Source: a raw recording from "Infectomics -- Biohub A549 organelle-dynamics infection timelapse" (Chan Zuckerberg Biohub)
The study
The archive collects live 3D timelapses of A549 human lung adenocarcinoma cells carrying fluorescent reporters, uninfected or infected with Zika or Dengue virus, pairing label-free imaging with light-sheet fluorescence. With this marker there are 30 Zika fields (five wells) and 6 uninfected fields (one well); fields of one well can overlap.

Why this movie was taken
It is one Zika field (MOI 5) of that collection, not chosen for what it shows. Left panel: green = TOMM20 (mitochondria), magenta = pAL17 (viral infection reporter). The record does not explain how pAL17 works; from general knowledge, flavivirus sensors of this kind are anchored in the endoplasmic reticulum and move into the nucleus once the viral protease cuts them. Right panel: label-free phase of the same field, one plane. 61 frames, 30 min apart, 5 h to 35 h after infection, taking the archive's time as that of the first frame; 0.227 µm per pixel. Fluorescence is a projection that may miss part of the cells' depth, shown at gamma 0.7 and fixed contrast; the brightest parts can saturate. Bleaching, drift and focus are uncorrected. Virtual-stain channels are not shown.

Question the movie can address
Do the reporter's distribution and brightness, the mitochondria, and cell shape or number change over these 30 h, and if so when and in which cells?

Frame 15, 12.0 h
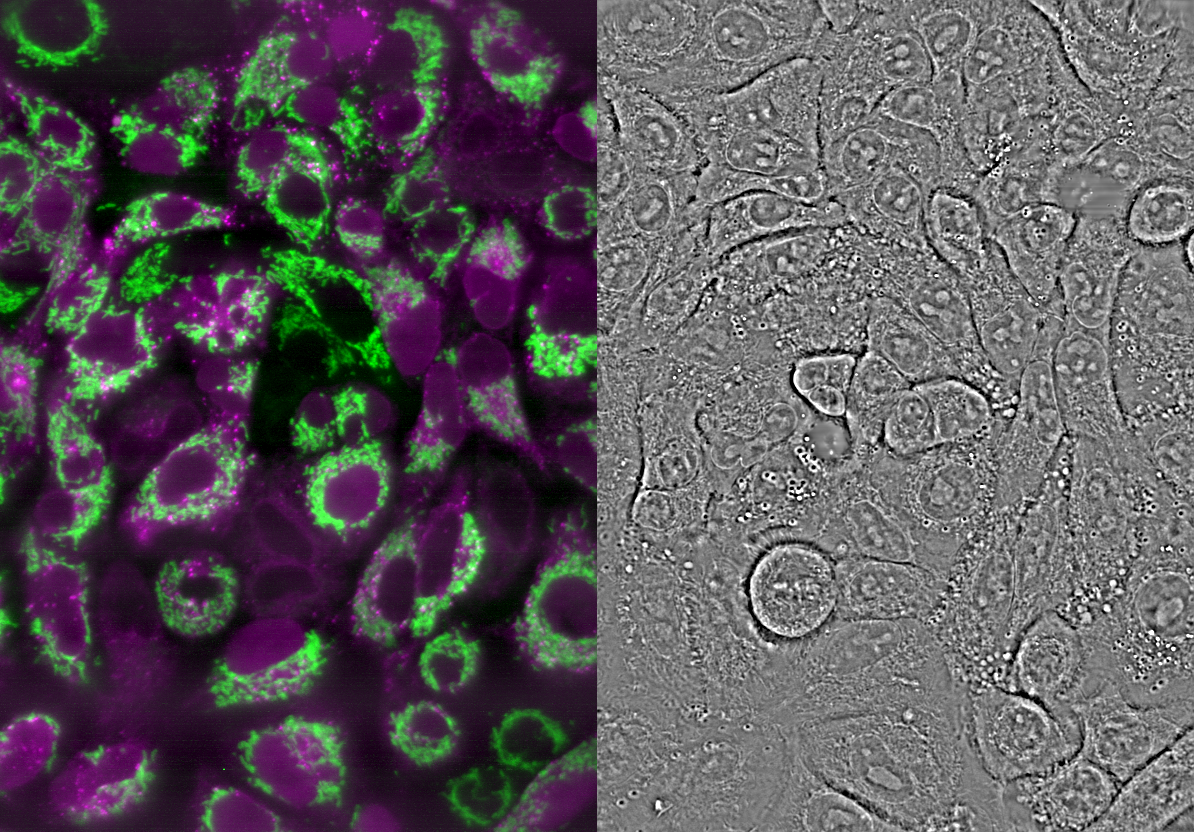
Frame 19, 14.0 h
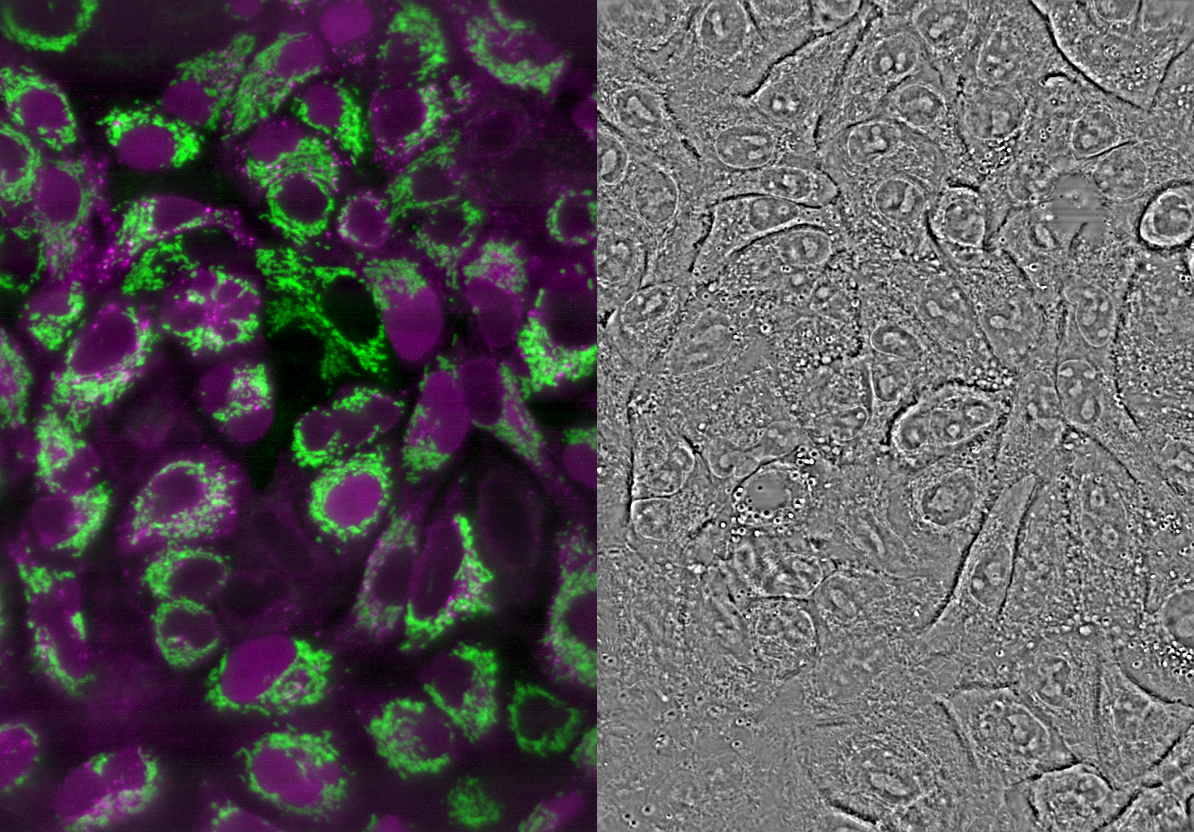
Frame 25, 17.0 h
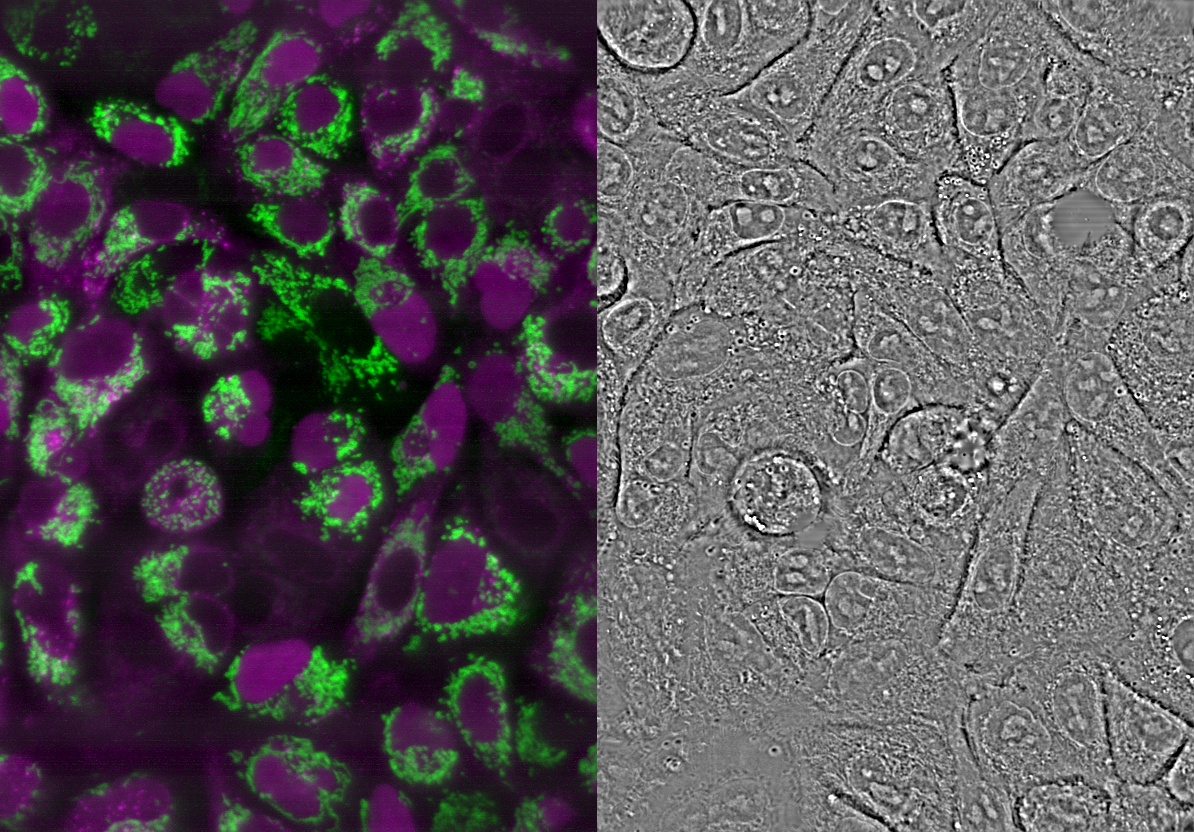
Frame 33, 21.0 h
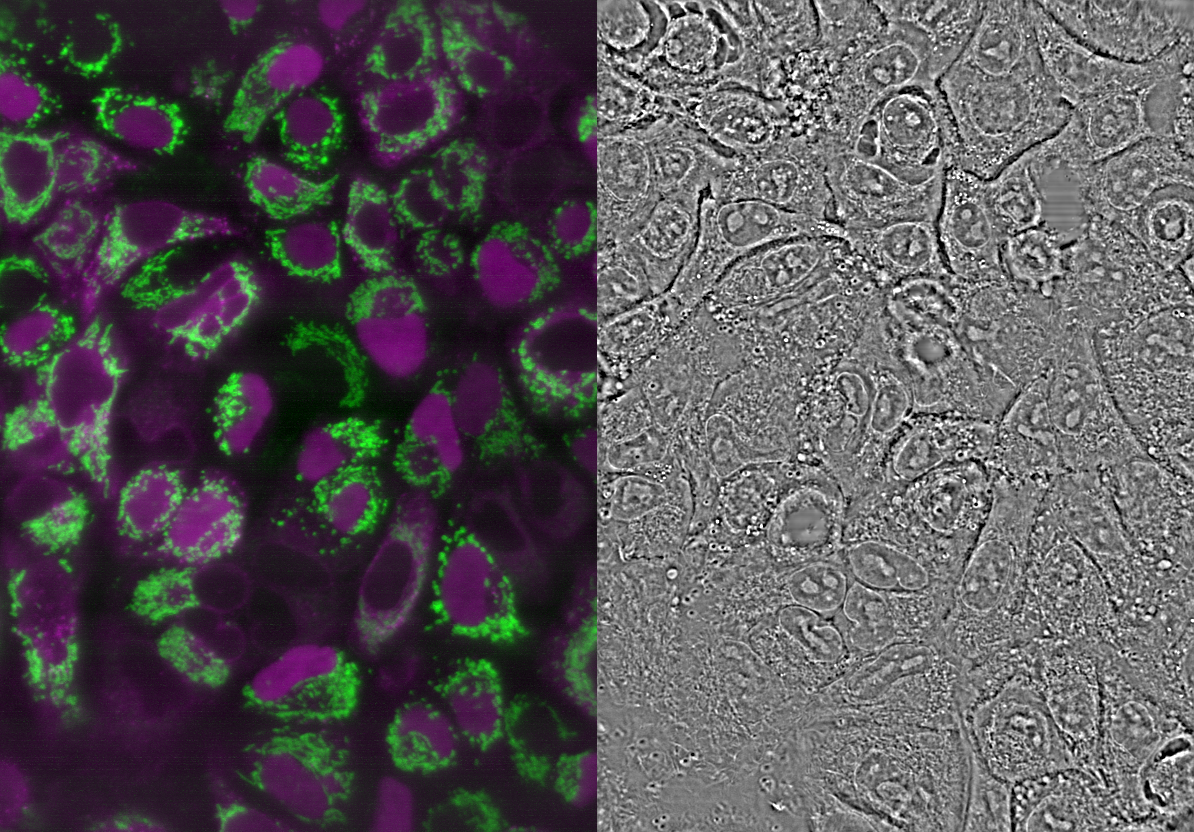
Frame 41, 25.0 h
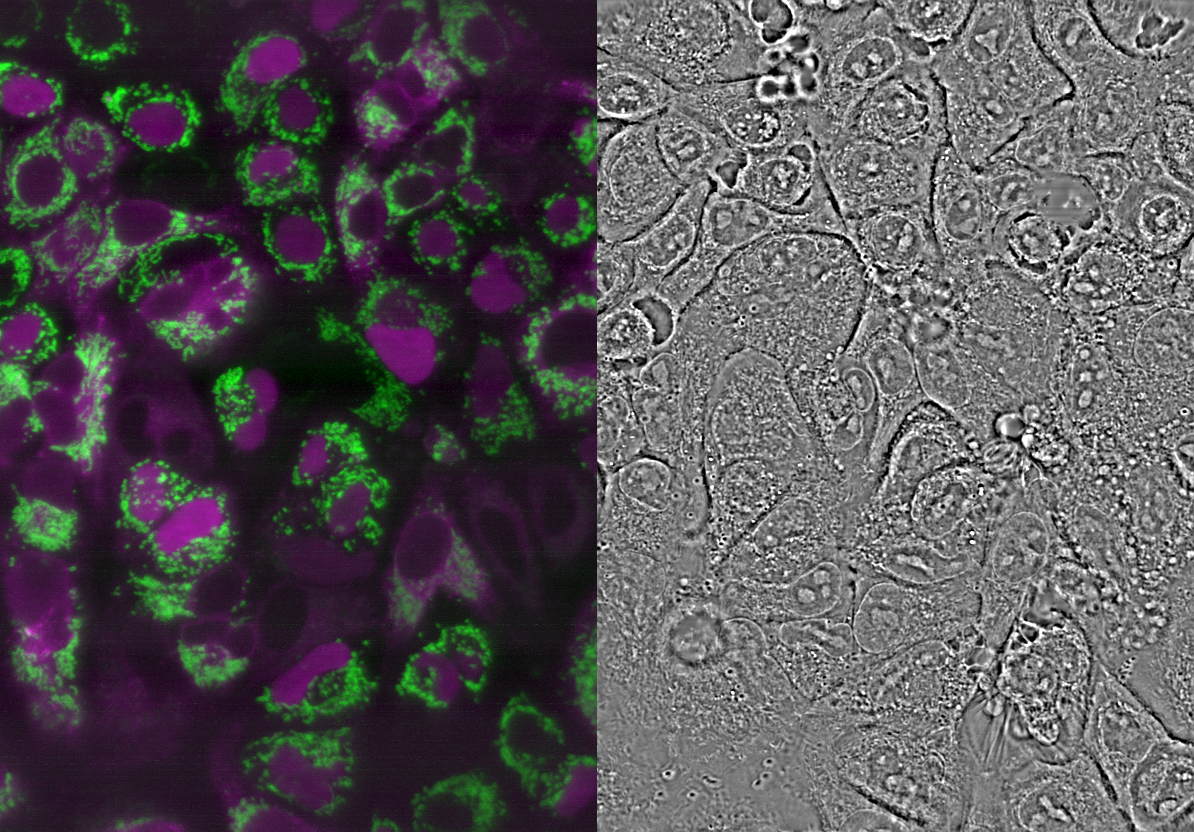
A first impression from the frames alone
The first clear reporter outlives many later ones, its nuclear signal fading while its mitochondria go from blobs to longer arcs. Frames: this nucleus is among the first to brighten (from about 12 h), looks strongest around 14-16 h, then appears dimmer late in the movie. Its mitochondria are short and blobby at about 17-26 h, with scattered fragments to one side, but by 33-35 h they form longer curved strands wrapped around the nucleus. The cell is still present at 35 h, although several later reporters have died. Inference: it may have passed a peak of viral activity and entered a more tolerant state, or it may be slowly shrinking toward death, since phase shows it compact with a thick border at the end. Bleaching explains some dimming but not the change of mitochondrial shape; contraction might.

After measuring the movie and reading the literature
Infected cell's nuclear reporter fades while cell survives
One of the first Zika-infected cells to light up slowly loses its nuclear signal yet is still there at 35 h, but 26 of 36 other infected-cell nuclei that could be fitted also fade within a day, and the change in its mitochondria is too weak to establish.

What came out against the finding comes first. Late mitochondrial elongation is not a significant trend over frames 44-61, and it does not follow the cell's shrinkage. Tolerance cannot be tested, because nothing here reports current viral activity.

The cell is real, trackable and alive at the last frame. Its nucleus acquires reporter at 11.5 h, peaks at 14.5-16 h, then loses 74% of mean and about 85% of integrated signal by 35 h. It was not replaced: the upper neighbour dies at 26-26.5 h while the tracked cell keeps its nucleolus and position.

The fading is ordinary. Across five Zika movies from five wells, 27 of 37 fitted nuclei, this one included, fade with half-life of 25 h or less; 9 are as fast as this cell or faster. The remaining 10 hold steady or fade slowly. The uninfected field gave one fitted track, not fading. Fits cover only bright nuclei tracked for 8 h or more. Three other nuclei in this field detected by 16 h are also tracked to 34.5 h or later. Deaths were not counted, so 'outlives many later ones' is unquantified.

Uninfected reporter falls with an apparent 4.7 h half-life to a plateau; the target falls more slowly without one. A released pool that bleaches and turns over with too little resupply would do this. That cause is inferred: host translation repression is known for flaviviruses, but synthesis was not measured, and the steady nuclei show that resupply must vary. Signal weakening after translocation in Zika-infected A549 cells was already described (PMC5850402).

Mitochondria look blobby at 20-26 h and form curved strands at 33-35 h. Windowed blobness is 0.185 then 0.133 and length 3.4 then 4.7 µm, but median length barely changes, and blobness also drifts in uninfected cells. The hull shrinks from 282-340 to 221-247 µm² and detached fragments vanish; phase shows a compact cell. Rearrangement in a compacting cell remains plausible, but strands appear at 27-27.5 h, before most shrinkage.

Could the data processing produce this? The fluorescence is a 2D projection that may miss depth. Gathering, overlap or tilt of short mitochondria could look like strands, so projection may account for much of the shape change. Bleaching is uncorrected and may explain much of the dimming; display gamma was removed, and no averaging or excerpting produces a 20 h smooth decline. Focus probably causes the dip at frame 55.

Seen: onset, peak, fading, survival, compaction, strands by eye in one cell. Untested: reduced resupply, contraction, fusion, tolerance. The source record has no results. Left as new are decay rates and a mitochondrial reversal that this movie does not establish.

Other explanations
1. Passed a viral peak and became tolerant (about 7%). For: alive at 35 h with some longer-looking strands. Against: nuclear reporter is accumulated product, not current protease activity; fading is common; TOMM20 also falls; cell is compact with no recovery. Not directly testable here.
2. Slow decline toward death (about 40% as a description of the final state, compatible with the best explanation). For: nuclear folding, smaller hull, thick border. Against: not dead at frame 61; movie ends.
3. True mitochondrial fusion (about 15%). For: windowed length 3.4 to 4.7 µm, blobness 0.185 to 0.133. Against: no trend over frames 44-61, 2D projection, no clear repeat.
4. Replacement by a neighbour (under 5%): against it, frame-by-frame tracking.
5. Focus or axial movement as main cause of fading (about 10%): smooth fall over 20 h argues against; it probably explains the dip at frame 55.
6. Real change in reporter degradation or viral activity (about 15%): would also give fading and is not separable from failed resupply here.

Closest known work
PMC5850402 (opened), nearest: Zika NS2B-NS3 nuclear reporter in live A549 at MOI 10; translocation from 9.5 h, later death, and cells trackable 'even if the nuclear signal subsequently weakens because of decreased expression or stability' (Movies S2, S3). Same: cell line, virus, reporter principle, fading with continued tracking. Differs: other construct, no mitochondria; passages read give no per-cell decay rate. Left as new: only decay rates, plus an unestablished mitochondrial change.
PMC5225315 (opened): host translation repression by flaviviruses including Zika in Huh7; A549 shown for dengue. No reporter fading.
PMC9640912 (opened): protease-released NLS reporter in dengue-infected U2OS, rising through its 20 h; differs in showing no fading.
PMC7381349 (opened): Zika fragments TOM20-labelled mitochondria in RPE cells, fixed at 48 h; notes disagreement on fusion versus fission across studies. No reversal in one cell.
PMC7785723, PMC10539660 (not opened, abstracts only): Zika-induced mitochondrial fragmentation or fission.

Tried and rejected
Replacement by a neighbour: rejected by tracking. Dilution in a bigger nucleus: rejected, integrated signal falls more than the mean. Fading unique to this cell: rejected, 26 of 36 others. Contraction as a demonstrated cause of the arcs: tested and not supported. Late re-elongation as a trend: tested and not significant. Low signal-to-noise as cause of the shape change: added noise hardly moved the metric. Blobness as a stand-alone fusion measure: non-specific. Late shape in 14 other cells: some tracks jump after the nucleus dims, so little weight. A first nucleus-tracking script returned nothing and was rewritten.

